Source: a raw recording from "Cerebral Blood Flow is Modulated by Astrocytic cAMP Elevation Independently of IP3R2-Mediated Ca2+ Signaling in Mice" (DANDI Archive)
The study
The authors ask whether raising cAMP in mouse cortical astrocytes, which wrap brain vessels, changes vessel diameter, and whether this needs calcium release through IP3R2. Astrocytes express bPAC, an enzyme that makes cAMP under blue light. Comparisons include control mice and IP3R2 knockouts.

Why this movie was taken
It is one of many recordings of bPAC and control mice given a 1 s blue-light pulse, and was not chosen for what it shows. Female bPAC mouse, 12 weeks, ketamine-xylazine anaesthesia; the metadata list the strain as B6.129S4-Itpr2^(tm1Kmik) (Itpr2 encodes IP3R2), but the caption gives no IP3R2 genotype. Somatosensory cortex from above, one-photon macroscope. Left: albumin-mScarlet in blood plasma, vessels bright. Right: smoothed change from the first 18 s, -5% black to +5% white, mid-grey none. Bright lines along both walls mean widening, dark lines narrowing; one of each means movement. Clip 0 to 119.2 s, 150 frames about 0.8 s apart, each averaging four; excerpt of a longer recording. Blue light 18.9 to 19.9 s; dimming of all vessels then is light leak. Sideways shifts were corrected and broad brightness changes divided out; slow, even vessel brightening can come from background bleaching. Scale unknown.

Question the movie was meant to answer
Do surface vessels change in diameter after the blue-light pulse, and if so which, in what direction, when and for how long?

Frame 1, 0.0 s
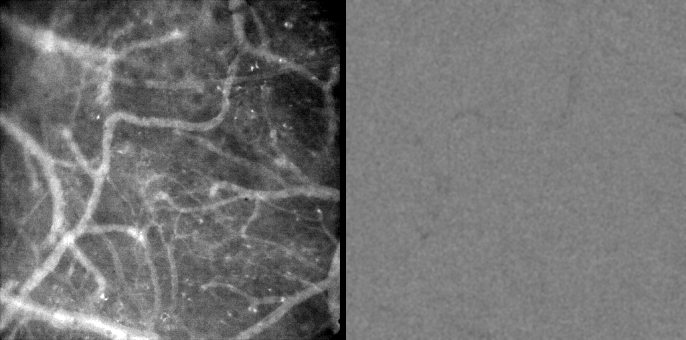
These are the surface vessels of the mouse somatosensory cortex, with albumin-mScarlet filling the plasma so that each bright width reports the lumen. The vessel walls and the astrocytes are unlabelled. Pial arteries carry blood across the cortex and feed penetrating arterioles, and veins collect it again. Smooth muscle around the arteries holds them partly constricted, so a small change in its tone changes flow, while veins have little muscle and mostly follow passively. Astrocytes cover the brain surface beneath these vessels and wrap the penetrating ones with endfeet, from where they could release signals that relax or contract the muscle. The blue pulse at 18.9 s should make bPAC raise cAMP in the astrocytes, testing whether that signal reaches the vessel wall.

The long, winding vessel of even calibre that crosses the upper field and descends toward the lower left is probably an artery; the broad, blurrier trunks are probably veins, though shape alone cannot settle this. The network is perfused and near its resting calibre, since the change map is almost uniformly grey. Faint dark traces along the winding vessel suggest it is marginally narrower than its pre-pulse average, perhaps from spontaneous vasomotion, which any light response must exceed.

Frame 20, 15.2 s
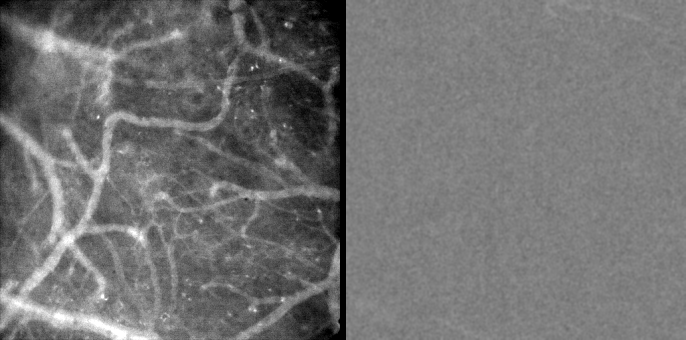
The arteries' smooth muscle is not perfectly still before the light pulse: the winding, probable artery slowly widens and narrows by about 2 to 3% around its resting calibre. It starts slightly narrow, widens at 7 to 8 s, when pale traces run along its whole course and in places follow both walls, narrows by about 2% near 12 s, and is close to rest again at 15.2 s. The probable veins keep their widths and the tissue does not shift with these swings, so they probably reflect spontaneous vasomotion and not movement. In anaesthetised rats, vasomotion near 0.1 Hz is likewise driven by the arterial tree (PMC12715225).

The faint pale lines now beside the upper right branch do not clearly outline both walls, so they are not evidence of widening.

This sets the yardstick: a response to astrocyte cAMP should exceed a widening of about 3%, outlast these swings of several seconds and follow both walls of a vessel.

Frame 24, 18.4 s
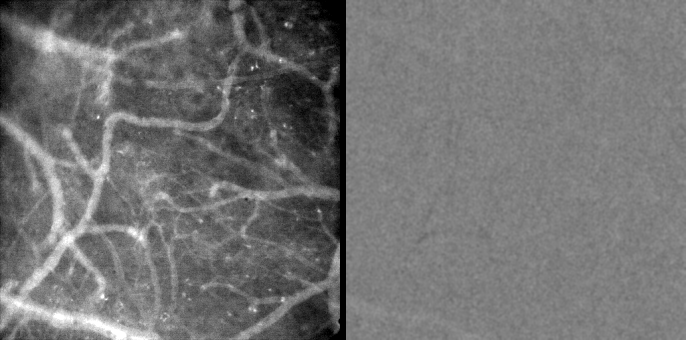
The winding, probable artery appears to tighten very slightly just before the blue light arrives, so the cause cannot be bPAC-made cAMP. From 16.8 s a faint dark trace marks its edge where it gives off the side branch in the lower left. By 17.6 and 18.4 s the trace runs further up the descending limb, where two weak parallel dark lines now suggest that both walls are drawing inward. The broader, probable veins show no comparable change, and the lumens look unchanged in the albumin image itself.

The smooth muscle is probably contracting a little, as in spontaneous vasomotion. Having dark lines on both sides argues against simple sideways movement, but the signal is barely above noise, and near the branch only one edge is clear.

The artery may therefore enter the pulse already drifting toward narrowing, so early darkening afterwards need not be a light response.

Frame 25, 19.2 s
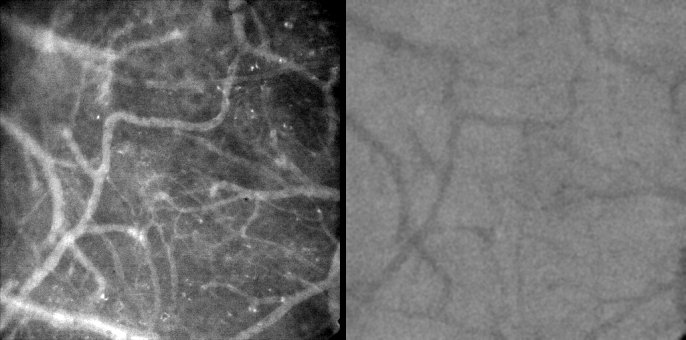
The blue light is now on, so bPAC in the astrocytes should be starting to turn ATP into cAMP, but the vessels show no response that can be read yet. Every vessel darkens together within one frame, probable veins as much as the winding artery, and the dark bands fill the lumens instead of lining their walls. The lumens keep their widths in the albumin image. Smooth muscle could hardly constrict arteries and poorly muscled veins equally within 0.3 s, so this is the expected light leak: stray light added everywhere lowers the contrast between plasma and tissue.

The leak also hides the artery's slight pre-pulse tightening, so that drift can be neither followed nor dismissed here. bPAC is known from other work to keep making cAMP for some seconds after the light ends, and any signal must still pass from astrocyte to muscle. A real response should therefore emerge after 19.9 s, along the walls of particular vessels.

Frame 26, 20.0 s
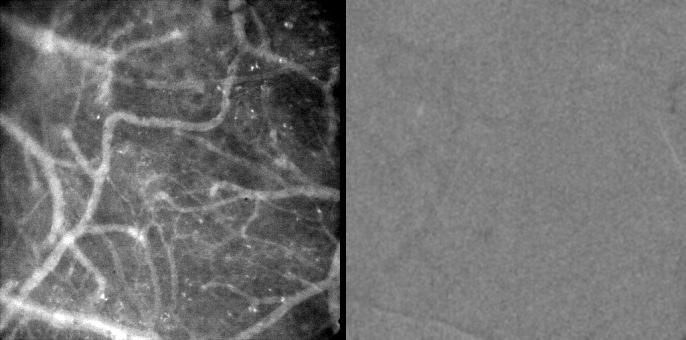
The surface vessels are back at their pre-pulse calibre as the light goes off, with no response yet from arterial muscle. The darkening of every vessel has vanished within one frame, and the change map is almost uniform grey. Lumens that had really narrowed could hardly all reopen in 0.8 s, so this supports light leak. The few remaining faint marks, such as a pale line along a thin vessel at the right margin, are single and no stronger than earlier flickers.

The paired dark lines along the winding, probable artery are no longer clear either, so the slight tightening before the pulse was at most a brief fluctuation, not a continuing drift.

Astrocyte cAMP is probably high by now, although nothing here reports it. A quiet vessel wall this early is expected if the signal must still pass through astrocyte pathways and a released messenger before changing muscle tone, so it does not yet argue against an effect.

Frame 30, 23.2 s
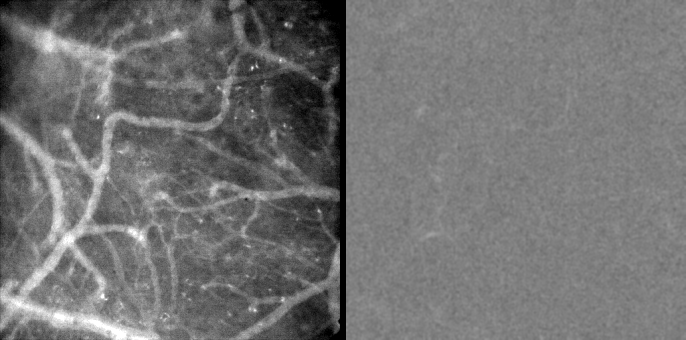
The winding, probable artery may be starting to widen, about 3.5 s after the light came on, though the sign is still weak. At 22.4 s a short pale line appears on the lower edge of its side branch, close to the branch's origin. It persists and lengthens at 23.2 s, while a fainter pale patch forms where another branch joins higher up and pale traces run along part of the descending limb. The lumen looks unchanged in the albumin image.

If plasma is filling space at these edges, the smooth muscle is probably beginning to relax. A few seconds' delay would suit astrocyte cAMP acting through a further messenger, but clear pale lines along both walls are still missing. The clearest spot is also where the edge darkened before the pulse, so spontaneous tone change or slight movement remains possible.

The broad trunk at the lower left shows a single dark edge that has faded by 23.2 s, more like movement than narrowing.

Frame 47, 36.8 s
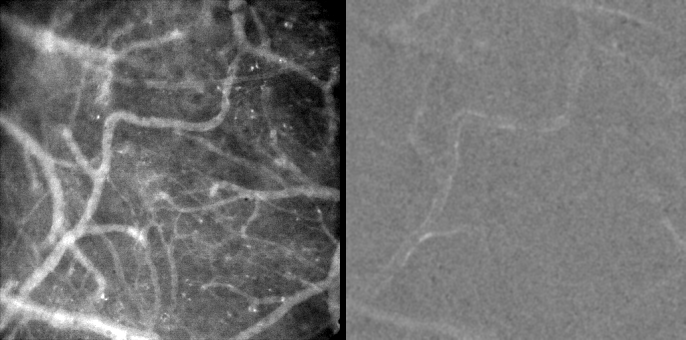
The winding, probable artery is now widening along much of its course, so its smooth muscle is probably relaxing. The hint at 23.2 s nearly faded by 25.6 s, so it was not yet a sustained onset. The artery widens again to nearly 4% at 29.6 s, little more than its resting swings, and almost loses this by 32.8 to 33.6 s. It then opens quickly, to about 5% at 35.2 s, and holds this at 36.8 s. Paired pale lines now follow both walls of the lower descending limb, where sideways movement should give one pale and one dark. Higher up, often only one edge is clear. The widening is hard to see by eye in the albumin image.

Most broad trunks keep their widths. At the lower-left trunk a dark upper edge and a pale lower edge appear at about 31 s, which looks more like displacement than dilation. This selectivity fits muscular arteries.

A sustained widening from about 15 s after the light ended fits slow signalling from astrocyte cAMP to muscle, but this recording alone cannot exclude spontaneous dilation under anaesthesia.

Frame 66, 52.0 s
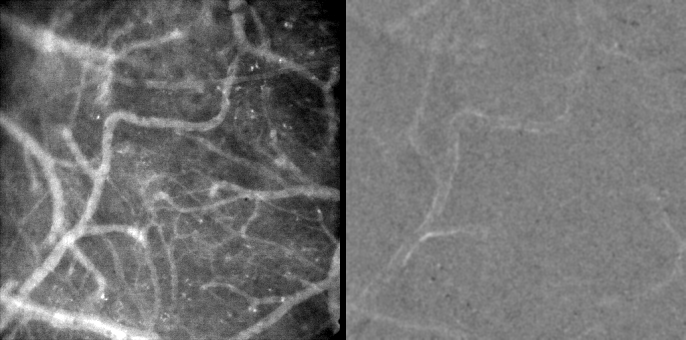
The winding, probable artery has moved into a sustained widening, so its smooth muscle is probably staying relaxed about 20 to 30 s after the light. Its width rises from about 6% above rest at 39 s to nearly 10% at 49.6 s, well beyond its resting swings of up to 3%. From 39.2 s paired pale lines follow both walls of the descending limb, and by 47.2 to 49.6 s they also run along the horizontal stretch and up the far limb. Lines on both walls over such length rule out simple sideways movement. The thinner branch from the upper left and the continuation beyond the far limb at the upper right widen too, by about 4 to 5%, so the response spans much of one connected arterial tree. The side branch widens mainly along its lower edge while its upper edge hardly changes, so slight displacement may add to widening there.

Most broad, probable veins stay within about 1% of their resting width, which favours active relaxation of arterial muscle over a general brightness drift. The shared timing could reflect astrocytes signalling throughout the lit field, or dilation spreading through coupled wall cells; the movie cannot separate these.

At 52.0 s the artery has narrowed to about 5% above rest, most visibly in its upper course. Recovery may be starting, but one weaker frame does not establish it.

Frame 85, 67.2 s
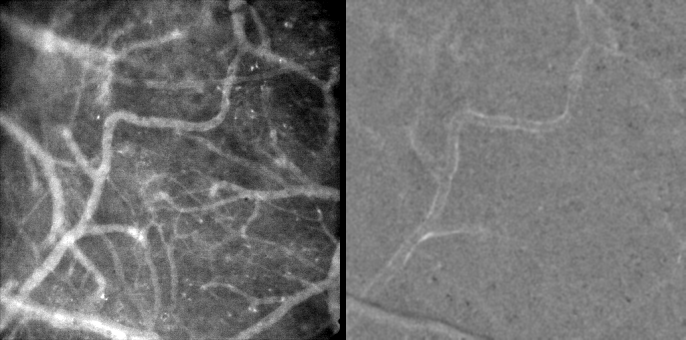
The winding, probable artery stays widened about 47 s after the light ended, so its smooth muscle is probably still relaxed. The fading at 52.0 s was not recovery: the artery reaches its widest, about 10% above rest, at 55 to 56 s, falls to about 5% at 64 to 65 s and is back near 9% at 67.2 s, with paired pale lines from the lower limb along the horizontal stretch and into the far limb. These swings are shared along the artery, while the tissue does not shift and the smaller veins keep their widths. They are probably vasomotion like that before the pulse, now riding on a dilated baseline, and not residual movement.

The broad trunk at the bottom develops a dark edge beside a pale one, clearest at 67.2 s, which indicates displacement, not a change in calibre. Movement may therefore add to the side branch's brighter lower edge, but not to the paired lines.

In neurons, currents driven by bPAC's cAMP fall by half in about 10 s after a brief flash (PMC8522238), so new cAMP synthesis has probably ended. If the light caused this dilation, lingering cAMP or a slow downstream messenger probably sustains it; a slow spontaneous dilation remains possible.

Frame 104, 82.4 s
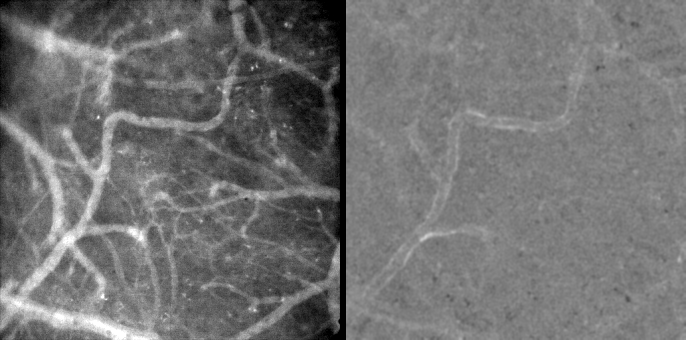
The winding, probable artery holds its widening about 62 s after the light ended, so its smooth muscle has probably not regained its resting tone. It stays about 8 to 9% wider than at rest, and paired pale lines still follow the descending limb to the lower left and the horizontal stretch at 82.4 s. The far limb is fainter and wavers, so it gives no reliable sign of local recovery. The artery's interior is now slightly pale too; a deeper plasma column in a wider vessel could do this, but so could background bleaching, so the wall lines remain the better evidence.

The broad trunk at the bottom loses most of its dark upper edge between about 72 and 82 s, while its lower edge stays pale. The displacement therefore partly reverses, but the remaining one-sided edge could be a lasting small shift or slight widening on one side. The side branch's lower edge likewise stays bright, with pale signal reaching its far end, and does not follow the trunk's movement; one-sided widening or a lasting small shift remains possible.

Such a plateau suggests a persistent relaxing signal, though this recording cannot show whether astrocyte cAMP supplies it.

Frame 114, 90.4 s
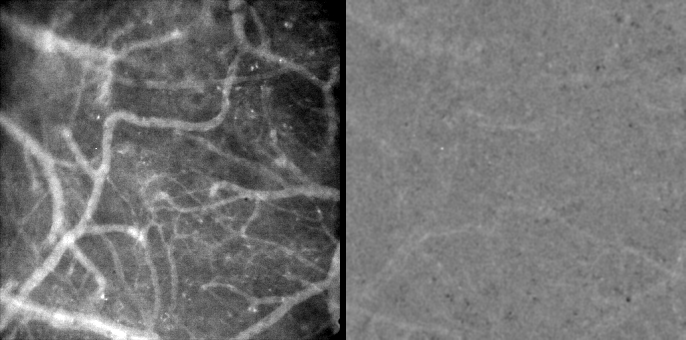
The winding, probable artery loses most of its widening about 70 s after the light ended, so its smooth muscle has probably contracted sharply. Paired pale lines still outline the descending limb and horizontal stretch at 88.8 s, when the artery is nearly 8% wider than at rest. By 90.4 s it is only about 2% wider, with a residue on the horizontal stretch and side branch, while the far limb and the continuation beyond it are back at resting width. No dark wall lines appear, so the artery has not clearly narrowed below its pre-pulse calibre.

The tissue neither shifts nor blurs as this happens, and the probable veins keep their widths, so movement or a focus shift is an unlikely cause. A drop within 1.6 s, shared along the arterial tree, is also too abrupt for gradual cAMP decay. It would suit a brief constriction, perhaps a larger vasomotion swing or a body-wide change such as in breathing or blood pressure, neither of which was recorded. Faint pale lines appear at the same moment along thin vessels at the lower right, possibly because their plasma content changed. The outline has weakened and returned before, though never this completely since the plateau formed, so lasting recovery is not yet established.

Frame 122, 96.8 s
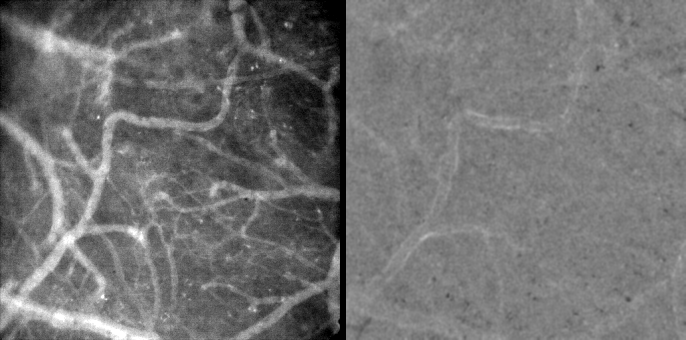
The winding, probable artery widens again after its brief collapse, so its smooth muscle is probably still under a relaxing influence about 77 s after the light ended. Paired pale lines return on the horizontal stretch by 92.8 s, on the lower limb at 93.6 s and up the descending limb at 94.4 s, and the far limb is faintly outlined by 96.8 s. The mean widening recovers from about 2% at 90.4 s to 6% at 94.4 s and 7% at 96.8 s, close to its level before the dip.

The loss took under 2 s and the return about 4 to 6 s, which would suit a short constriction followed by slower relaxation, on top of a lasting dilation. The tissue stays in place and in focus, so the dip is probably a real change in arterial calibre, though its trigger is not recorded. Thin vessels below the side branch brighten at 91.2 s and the bottom trunk's pale lower edge strengthens at 92.8 s, both briefly. A passing change in venous or small-vessel filling could do this, but local displacement of the trunk remains possible. The staggered return may only reflect where the signal clears the noise, so it does not show dilation spreading along the wall.

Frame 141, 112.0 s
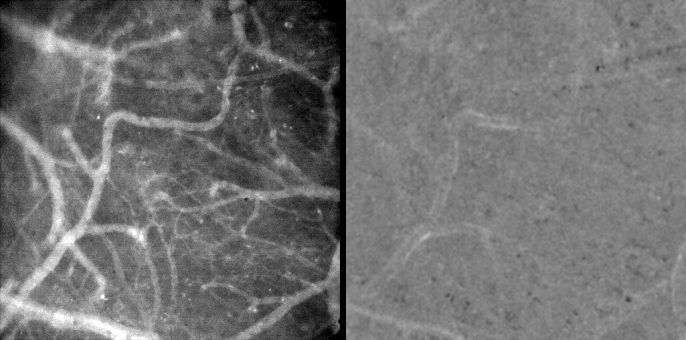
The winding, probable artery is still wider than before the pulse about 92 s after the light ended, but it may be starting to regain tone. Its widening is back near 8% at 97.6 to 98.4 s, with paired pale lines on the lower limb and along the whole horizontal stretch. It then swings between about 4 and 7%: it drops at 104 to 105 s, recovers by 106 to 107 s, when the lower limb is still clearly paired, and settles near 5% from 108 s. By 112.0 s the far limb has almost vanished, only the near half of the horizontal stretch stays clearly outlined, and the lower limb shows mainly one edge.

Smooth muscle is probably contracting again slowly, as a relaxing signal wanes; this would suit fading cAMP or messenger better than the abrupt dip at 90.4 s did. The continuing swings make the decline provisional.

The side branch's lower edge remains brighter than its upper one but is weaker than on the plateau, so it declines with its parent. The bottom trunk, probably a vein, keeps a pale lower edge without a matching upper one, which could be movement, brightness drift or one-sided widening and is not firm evidence of venous dilation.

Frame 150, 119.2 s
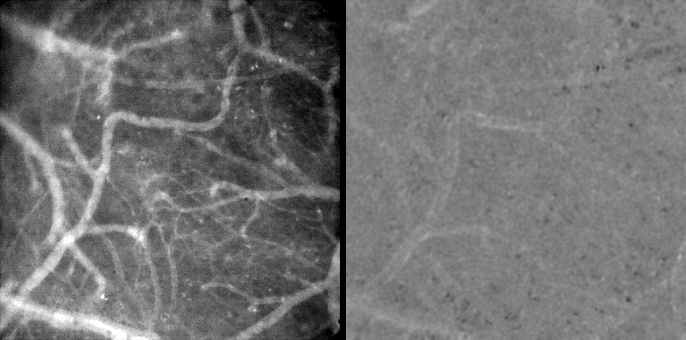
The winding, probable artery is still about 5 to 6% wider than before the pulse about 99 s after the light ended, so its smooth muscle has regained only part of its tone. The weak outline at 112.0 s was partly another waver, since paired pale lines briefly return on the descending and lower limbs at 113.6 s, when the widening reaches nearly 8%. They then weaken, and by 119.2 s the horizontal stretch keeps faint wall lines while the lower limbs are mostly diffusely pale, which bleaching could contribute to. The side branch's lower edge also stays weak but visible; it has faded along with the parent artery, so it was not simply a fixed displacement. The bottom trunk's lower edge remains pale while its upper edge is unchanged, so slight one-sided venous widening cannot be excluded, though a shift or bleaching could explain it.

Overall, this artery widened convincingly about 15 s after the pulse, held a wavering plateau, and had not fully recovered when the clip ended. A relaxing signal set off by astrocyte cAMP could explain this, but spontaneous dilation remains possible in a single recording, and the uncertain IP3R2 genotype leaves calcium's role open.

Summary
Albumin-mScarlet fills the plasma, so the movie reports lumen width, while the smooth muscle that sets it and the astrocytes are unlabelled. Until 18.4 s, the winding, probable artery swung by about 2 to 3% around its resting width, probably vasomotion, and was slightly narrow just before the light. At 19.2 s all vessels dimmed together from light leak and had recovered by 20.0 s. Small widenings at 22 to 24 s and near 30 s hardly exceeded the resting swings and were almost lost at 33.6 s. From about 35 s the artery widened steadily, reaching about 10% at 55 to 56 s, so its smooth muscle had probably relaxed. It wavered around 8%, fell to about 2% at 90.4 s, returned by about 97 s and settled at 5 to 6% by 119.2 s. Most broad, probable veins kept their widths. Astrocyte cAMP could have triggered a slow relaxing signal, but neither cAMP nor that signal was visible.

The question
The movie shows arterial widening after the pulse, but not its cause. The winding, probable artery, its upper left and side branches and its upper right continuation widened together, the main course by about 8% on average. A doubtful hint came about 3.5 s after light onset, and a sustained widening about 15 s after the light ended, lasting with one near-complete interruption for at least 80 s. Recovery was incomplete when the clip ended. Frames at 36.8, 55.2, 67.2, 82.4 and 98.4 s show the widening; 90.4 s shows the dip and 119.2 s the remainder. Most probable veins stayed within about 1 to 2%; the bottom trunk moved and kept a pale lower edge, so slight one-sided widening there is not excluded. Scale is unknown, so only percentages can be given. Among other recordings of the dataset, probable arteries of two other bPAC mice widened by about 5 to 8%, mostly within 5 to 15 s of the pulse, and largely recovered within the clip. In one control mouse an artery also widened slowly, by up to about 4%, and in the other none did. The response here exceeds these two controls, but that control shows that slow dilation can occur without bPAC, so cAMP as the cause is plausible and not proven. The uncertain genotype leaves IP3R2's role open.

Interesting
1. The artery's widening nearly vanished within 1.6 s at 90.4 s and returned over about 4 to 6 s. The tissue neither shifted nor blurred and the veins kept their widths, so this was probably a brief constriction on top of a lasting dilation. Its trigger is unknown; smaller shared swings every 10 to 15 s suggest vasomotion, but a change in breathing or blood pressure is possible. Recording both, with smooth-muscle calcium imaging, would test it.

2. The side branch widened mainly along its lower edge, with the upper edge almost still, and this edge faded along with its parent. One wall may yield more than the other, or the branch may have shifted reversibly as its parent widened. The asymmetry is fairly sure, its cause is not. Two-photon cross-sections with labelled smooth muscle would separate these.

3. Bright puncta beside vessels at the upper right keep their places from 0.0 to 119.2 s, so they are not flowing plasma. They could be meningeal or perivascular macrophages that have taken up albumin, though this is a guess and autofluorescent deposits are possible. CD206 staining, and imaging before albumin-mScarlet is expressed, would test it.

